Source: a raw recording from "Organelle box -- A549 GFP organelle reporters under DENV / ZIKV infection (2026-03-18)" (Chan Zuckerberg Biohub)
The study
Live A549 human lung adenocarcinoma cells, each well carrying one GFP-tagged organelle marker, are imaged in 3D every 6 h on a spinning-disk confocal in two uninfected wells, a Dengue-virus well and a Zika-virus well.

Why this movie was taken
It is one field of a systematic collection pairing organelle reporters with label-free phase over time; it was not chosen for what it shows and may be uneventful. It comes from the Zika well, D1 (9 fields with this marker; fields of one well may overlap and are not independent replicates). Left: GFP-tagged MAP4, a marker for microtubules, as a maximum projection that may not span the cells' whole depth; gamma 0.7, and the brightest parts can saturate. Right: one plane of phase reconstructed from brightfield. Grey panels, 0.353 µm per pixel. Only 4 frames, 0, 6, 12 and 18 h after the first; filming began a few hours after virus was added, dose not given. No channel reports which cells are infected. Cells can move, divide or detach unseen between frames. Contrast is fixed; bleaching, drift and focus are uncorrected.

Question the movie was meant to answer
Do the MAP4 pattern, cell shape or cell number change over 18 h in the Zika well, and in which cells, compared with uninfected fields?

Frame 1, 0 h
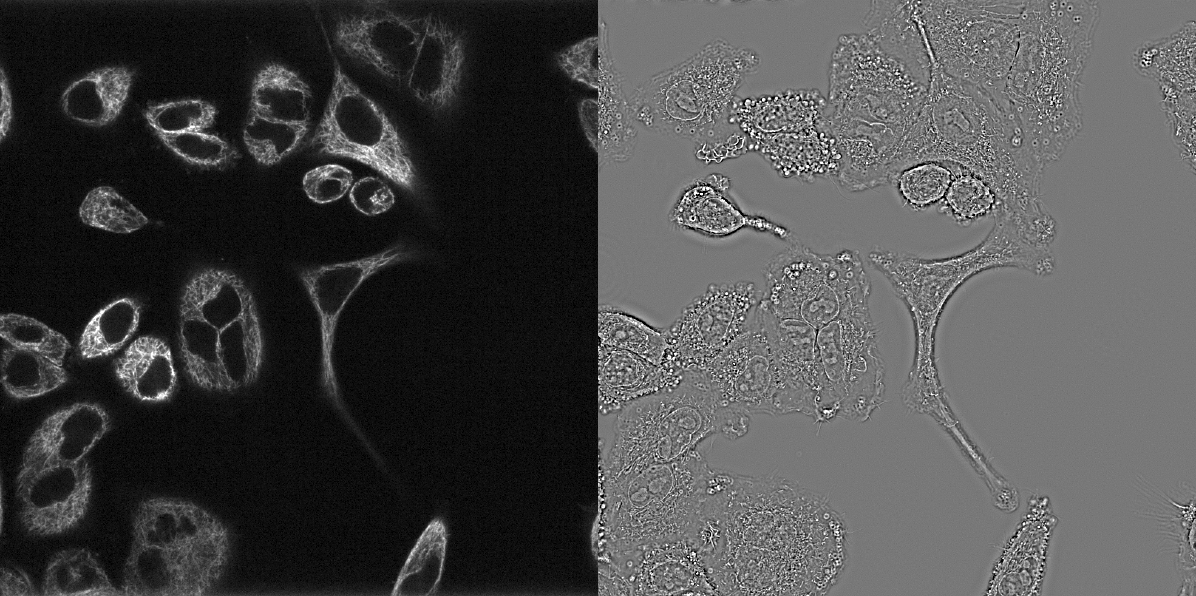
These A549 cells are lung epithelial cells whose microtubules carry GFP-MAP4, a protein that binds along the microtubule lattice and helps stabilise it. Microtubules grow and shrink constantly, position organelles, carry vesicles and, at division, are rebuilt into a spindle. Zika replicates on ER membranes; in other work on A549 cells its replication sites gather at the microtubule-organising centre beside the nucleus, and a microtubule cage forms around both (PMC13288479). The experiment asks whether such remodelling, or cell loss, appears here.

A few hours after virus addition, most cells hold intact interphase arrays: fine MAP4 filaments surround dark nuclei that exclude the protein. One elongated cell bundles its microtubules along its long processes, as expected of a polarised, probably migrating cell. Two small rounded neighbours have cortical MAP4 rings, one with a bright internal cluster; they are probably recent daughters, though stressed, rounding cells could look similar. Thin MAP4-lined partitions separate three nuclei in one island, which may be a multinucleate cell or tightly packed cells.

Several nuclei are notched beside dense MAP4. That recalls the Zika cage, but an ordinary centrosome-centred array can do this, and uninfected fields of the same experiment show the same notches and partitions. With no marker for infected cells, this frame is the baseline. About half of the substrate is still free, leaving room to spread and divide.

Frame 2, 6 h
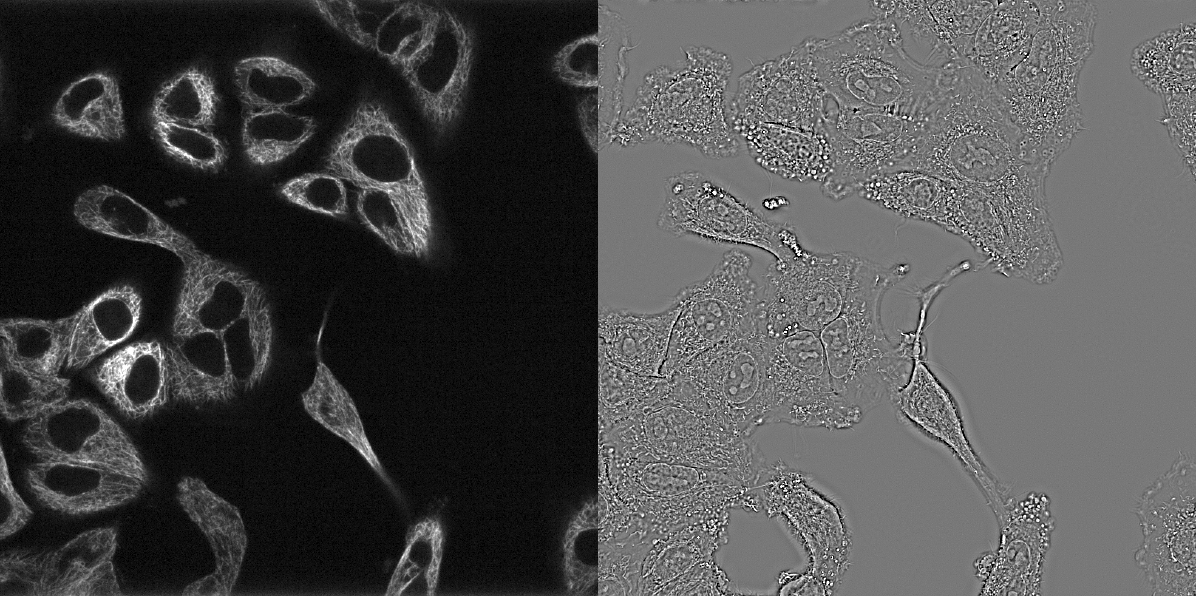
The cells are mostly spreading and migrating, with no clear sign of loss or collapse of their microtubule arrays. Where the two rounded cells sat, two flattened cells now lie against their large neighbour, with MAP4 filaments around oval nuclei. If these are the same pair, they have re-adhered and rebuilt interphase arrays, which favours recent daughters over dying cells.

The elongated cell has drawn its upper arm into a thin tail, and its body has moved toward the cell below. Microtubules are bundled along this axis, probably supporting transport and polarity while actomyosin retracts the rear. The teardrop-shaped cell has extended to meet the three-nucleus island. The island keeps its thin partitions while its outer array fans toward a broader margin. In phase, the seam between its two lower nuclei runs on past them into the cytoplasm, as a border between cells would. Tightly pressed cells, perhaps recent daughters, therefore fit better than one multinucleate cell, though neither is proven.

Dense perinuclear MAP4 persists in cells that already had it, without an obvious new cage. Infection may be absent, too early or simply invisible to this marker.

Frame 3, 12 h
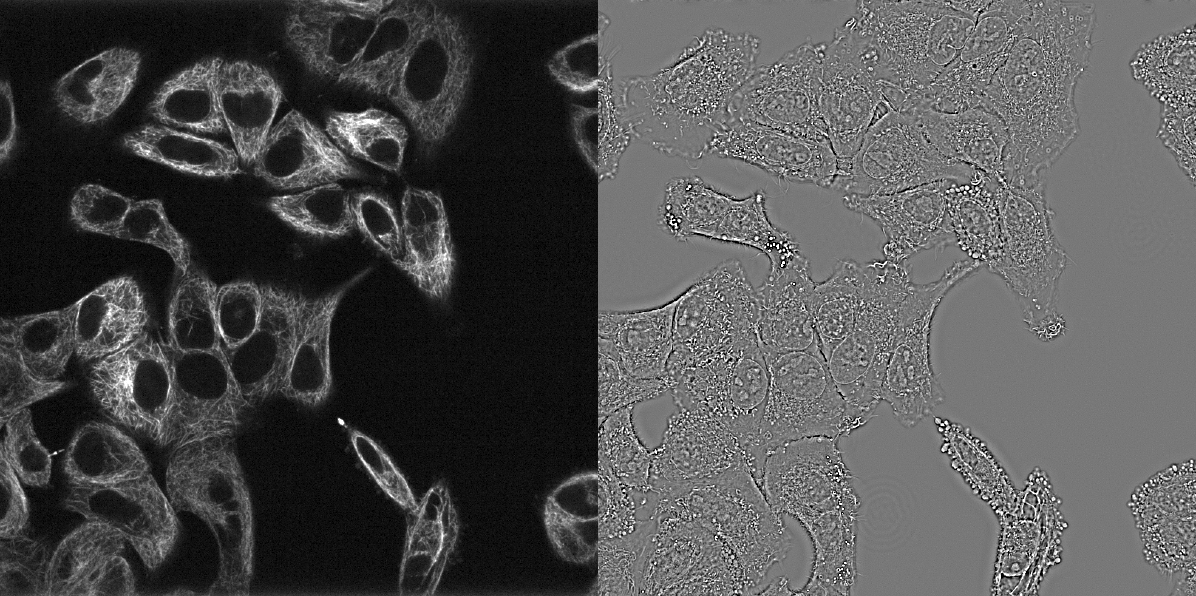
The population is still growing and knitting together, with no sign of widespread microtubule collapse or cell loss; cells now cover about 62% of the field, against 51% at the start, much as in uninfected fields. The former three-nucleus island now holds about five nuclei, joined by division, migration or both. Several sit inside their own MAP4 outlines, and one has a complete ring. Uninfected cells packed together show similar rings, so the ring does not by itself mean a Zika cage.

The teardrop cell now shows two nuclear voids split by a MAP4 partition, probably the product of an unseen division. At the lower left, bright MAP4 spots lie between two neighbours, as expected of a midbody, where bundled microtubules persist until abscission.

Where the elongated cell lay there are now two cells. One sits at the island's edge and sends a MAP4-filled process to the right-hand cluster, toward which the old tail pointed. The other is slender and ends in a bright tip facing it, perhaps a midbody remnant. They could be daughters of the elongated cell, but six hours hide the link.

The spindle-shaped cell at the lower field edge holds a few small, sharply outlined MAP4-free pockets, about 4 µm across, apart from its nucleus. These could be early vacuoles, or folds where two cells overlap. Elsewhere some cells keep dense MAP4 beside the nucleus, yet no distinct new cage is evident.

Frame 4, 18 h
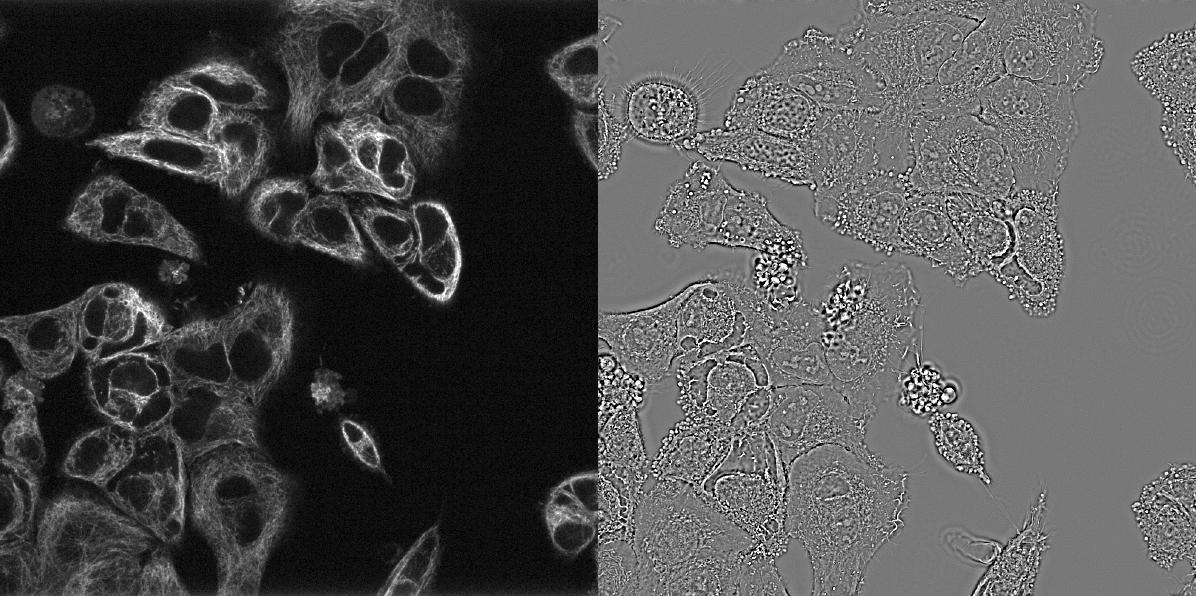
The culture has shifted from growth to injury, and unevenly. Blebbed, granular bodies with only faint, clumped MAP4 now lie along the upper edge of the island, beside the slender cell and at the left, as expected of dying cells whose microtubule arrays have broken down. The island has lost several nuclei, probably including some of these. Spreading has almost stopped: cell cover rises only from 62 to 64%, while each of four uninfected fields gains about seven points in the same interval.

Other cells stay attached but open large MAP4-free compartments beside their nuclei. In the left-hand pair these are crescents up to about 7 by 16 µm, curving around a rounded, granular cell centre, with microtubules squeezed into thin rims inside and outside them. The lower-left pair and the right-hand cluster show similar spaces, sharply bounded in phase, though some of the dark clefts may be gaps between cells. Most interiors look smoother than cytoplasm, which suggests fluid. Zika swells ER-derived vacuoles before a paraptosis-like death in other human cells (PMC6971992), so this is a plausible cytopathic effect; a cell engulfed in a neighbour would also be ringed by a crescent space. Another field of the Zika well shows compartments and blebbed bodies at this time; the four uninfected fields show no comparable crescents.

The rounded upper-left cell keeps retraction fibres and diffuse MAP4, so it may be mitotic or dying; similar rounded cells occur in uninfected fields, so it says little about infection. Nuclei curved around dense MAP4 are also common there and do not establish a cage. Neighbours at the top retain fine arrays, perhaps uninfected or at an earlier stage.

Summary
In these cells, MAP4-bound microtubules position organelles, support cell shape and are rebuilt at each division. At 0 h most cells held intact interphase arrays around smooth or notched nuclei. By 6 h they had spread and migrated, and the two rounded cells appeared to have re-adhered with normal arrays. By 12 h the patches were fuller, and paired nuclei and midbody-like MAP4 spots point to continuing division; one cell at the field edge already held a few small MAP4-free pockets.

Between 12 and 18 h the population split. Several blebbed bodies with faint, clumped MAP4 appeared, as expected of dying cells. In the left and right clusters, attached cells opened large MAP4-free compartments that pressed microtubules into rims and strands. Cells at the top kept fine arrays, and spreading nearly stopped.

Zika gathers ER and microtubules beside the nucleus in A549 cells (PMC13288479) and can cause swollen ER vacuoles and death in other human cells (PMC6971992). This late, uneven injury fits the second better than the first, but infection was not measured here. Death this soon would be early: a study of wild-type A549 cells found no loss of cover over six days at low dose and cites apoptosis at 48 h after high dose (PMC7349056).

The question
Largely yes for this field. MAP4 pattern and cell shape change clearly, mainly at 18 h: compartments bounded by MAP4 rims in the left and right clusters, and blebbed bodies around the island and at the left. Four uninfected fields from two wells show no comparable crescents or cluster of blebbed bodies, although they do contain notched nuclei, tight MAP4 rings and occasional rounded or blebbed cells, so those alone are not signs of infection. A second field of the Zika well shows compartments and blebbed bodies too. In both Zika fields the share of cell area with coarse, high-contrast phase texture rises from about 17% at 12 h to about a third at 18 h; uninfected fields stay at 10–15% at 18 h. Cell cover gains only 1 to 1.5 points in that interval, against about 7 in uninfected fields. No unmistakable perinuclear cage appears. Cell number seems to rise to 12 h; by 18 h the island has fewer nuclei, but movement across the field's edges prevents a firm count. Crowding and ordinary imaging stress are less likely causes, because uninfected fields grew as full. A fault of this one well cannot be excluded, and the movie cannot say which cells are infected.

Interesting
1. MAP4 density does not predict which cells open compartments. The left-hand pair was bright at 12 h, but the lower-left pair, which opens one of the largest, was no brighter than the unaffected top cells, while the bright upper patch stayed intact. High reporter expression is therefore an unlikely sole cause; unequal infection is a guess. Moderate confidence. Test: track every 15 min and stain for viral envelope or dsRNA.

2. The compartments' identity is open: swollen ER, macropinosomes, spaces around engulfed neighbours, or partly gaps between cells. Their mostly smooth interiors suggest fluid; the round, MAP4-rimmed bodies they enclose could be the cell's own centre or an engulfed cell. Confident that the compartments exist, unsure what they are. Test: ER and plasma-membrane markers, dextran uptake, and 3D or electron microscopy.

3. The tailed cell at the island's edge is gone at 18 h, and a blebbed body lies near its place, while the slender cell survives. If they were sisters, their fates diverged, perhaps through unequal viral load or antiviral signalling. Low confidence. Test: lineage tracking with a viral reporter and a caspase sensor.

